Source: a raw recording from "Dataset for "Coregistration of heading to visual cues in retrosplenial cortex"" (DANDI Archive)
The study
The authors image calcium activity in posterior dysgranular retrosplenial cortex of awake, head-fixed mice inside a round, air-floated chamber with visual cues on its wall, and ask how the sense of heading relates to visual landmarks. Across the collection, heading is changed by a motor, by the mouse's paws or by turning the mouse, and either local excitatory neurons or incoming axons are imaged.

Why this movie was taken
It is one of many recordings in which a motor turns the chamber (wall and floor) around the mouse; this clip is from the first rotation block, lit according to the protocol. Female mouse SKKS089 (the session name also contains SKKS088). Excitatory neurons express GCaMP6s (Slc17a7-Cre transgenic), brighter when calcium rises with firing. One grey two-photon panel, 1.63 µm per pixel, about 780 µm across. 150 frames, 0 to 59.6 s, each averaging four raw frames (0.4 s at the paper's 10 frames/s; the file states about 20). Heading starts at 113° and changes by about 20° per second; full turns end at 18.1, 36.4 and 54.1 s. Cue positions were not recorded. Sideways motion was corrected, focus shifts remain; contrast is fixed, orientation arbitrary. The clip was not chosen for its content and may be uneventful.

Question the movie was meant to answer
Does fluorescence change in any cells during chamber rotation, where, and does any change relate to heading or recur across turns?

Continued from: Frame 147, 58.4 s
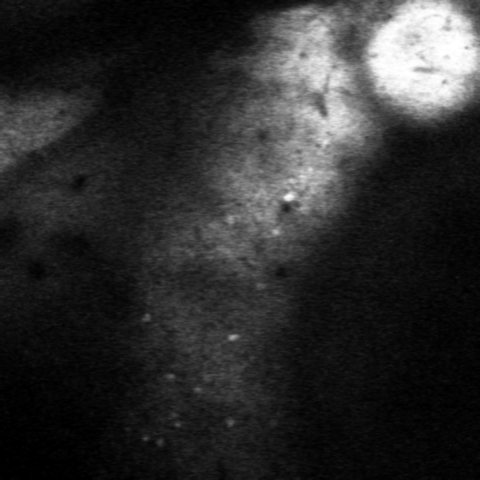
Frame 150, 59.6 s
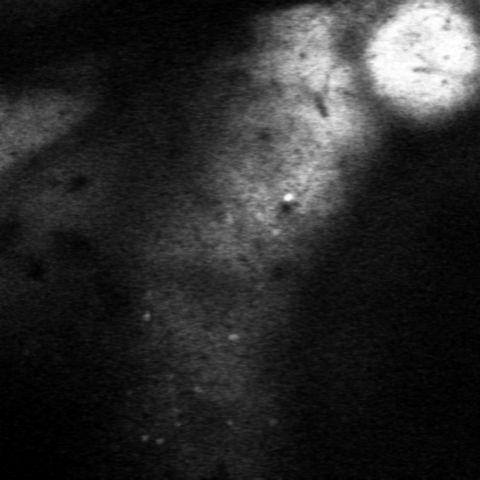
The cell touching the round vessel keeps its calcium high between about 90° and 110° into the fourth turn, while an excitatory neuron at the outer edge of the dimmer tissue probably fires. That neuron peaks at 58.8 s and has begun to fade by 59.6 s, and the deepest pair brightens slightly before dimming. The triangular neuron's weak spot fades away and the compact soma near the round vessel is about as bright as at 58.4 s. Several small dimmer-tissue bodies weaken, but the vessels keep the same outline, so calcium clearing is as likely as drift.

The vessel-side cell stays bright at an angle where signal there fell on earlier turns, further evidence against tuning.

Overall, scattered cells changed throughout, many probably through firing. The best link to chamber angle is one neuropil-band soma that peaked at about 247°, 238° and 238° on the three full turns, with the vessels in much the same focus. It was also moderately active at other angles in the third turn, and the clip ends before the fourth turn reaches 240°. Three repeats without known cue positions, body video or a stationary baseline cannot show whether heading, a visual cue or a repeated movement drove it.

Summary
Excitatory neurons in retrosplenial cortex are known to combine visual landmark and head-direction input; firing admits calcium, which GCaMP6s reports with slow decay. Here the head stayed fixed while the chamber turned, so cues and floor moved without vestibular input. During the first 6 s the cortex shifted repeatedly in depth, changing vessel outlines and groups of cells together. Later the plane was mostly steady, with brief shifts near 19.6 to 20.4, 24.0, 30.8, 46.4 to 47.6, 54.4 and 55.6 s, and cells changed individually. One neuropil-band soma peaked at 12.4, 30.0 and 48.0 s. Its neighbour toward the elongated vessel fired only in the first turn (13.6 s); another, at the border with the dimmer tissue, was weak in the second turn and bright from 41.6 to 54.0 s apart from a dip that was probably defocus. A triangular neuron lit up within 0.4 s at 6.4 s, stayed bright for most of three turns and faded from 54.8 s. No coordinated activation of the population was visible.

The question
Yes, in part. Fluorescence changes during rotation in scattered cells of the neuropil band, beside the round vessel and in the dimmer tissue (compare 7.2, 34.4, 47.2 and 59.6 s). Many changes have the fast rise and slow fall of firing while the vessels hold still; others follow focus shifts. One soma recurs: it peaked about 247°, 238° and 238° into the three turns, at a heading near 350° to 0°, and its profile across turns was more alike (mean correlation 0.91) than that of any of 46 other cells. Its response is broad, half its peak lasting 90° to 150°, as expected from slow calcium clearing, and it was also moderately bright at other angles in the third turn. Other cells changed at inconsistent angles. This is a link to chamber angle, not proof of heading tuning: there are only three full turns, no cue positions and no stationary baseline.

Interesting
1. The recurring soma brightened while the vessels looked much the same in its bright and dark periods. Brief depth shifts did occur near 239°, 254° and 230° (12.0, 30.8 and 47.6 s), yet the soma was no brighter during them than just after. Confidence is moderate to high that it fired, low that heading is the cause, since the mouse may have moved at that angle each turn. Body video, darkness and reversed rotation would separate these.

2. The triangular neuron was invisible at 3.2 s but bright at 24.0 s, when a depth jerk restored a closely similar vessel pattern. That favours sustained firing over focus for its appearance. Confidence is moderate, since its depth profile is unknown and its centre was at the display limit; repeated depth stacks or a second, calcium-independent fluorophore would decide.

3. Neighbours about 35 µm apart in the dimmer tissue diverge: both are bright at 47.2 s, then one fades over several seconds for good while the other fades and returns at 56.4 s. This could mean sparse, cell-specific input and not shared arousal. Confidence is moderate that they differ, low that firing explains all of it, since somata may lie at different depths. Motion-corrected volume imaging would test this.

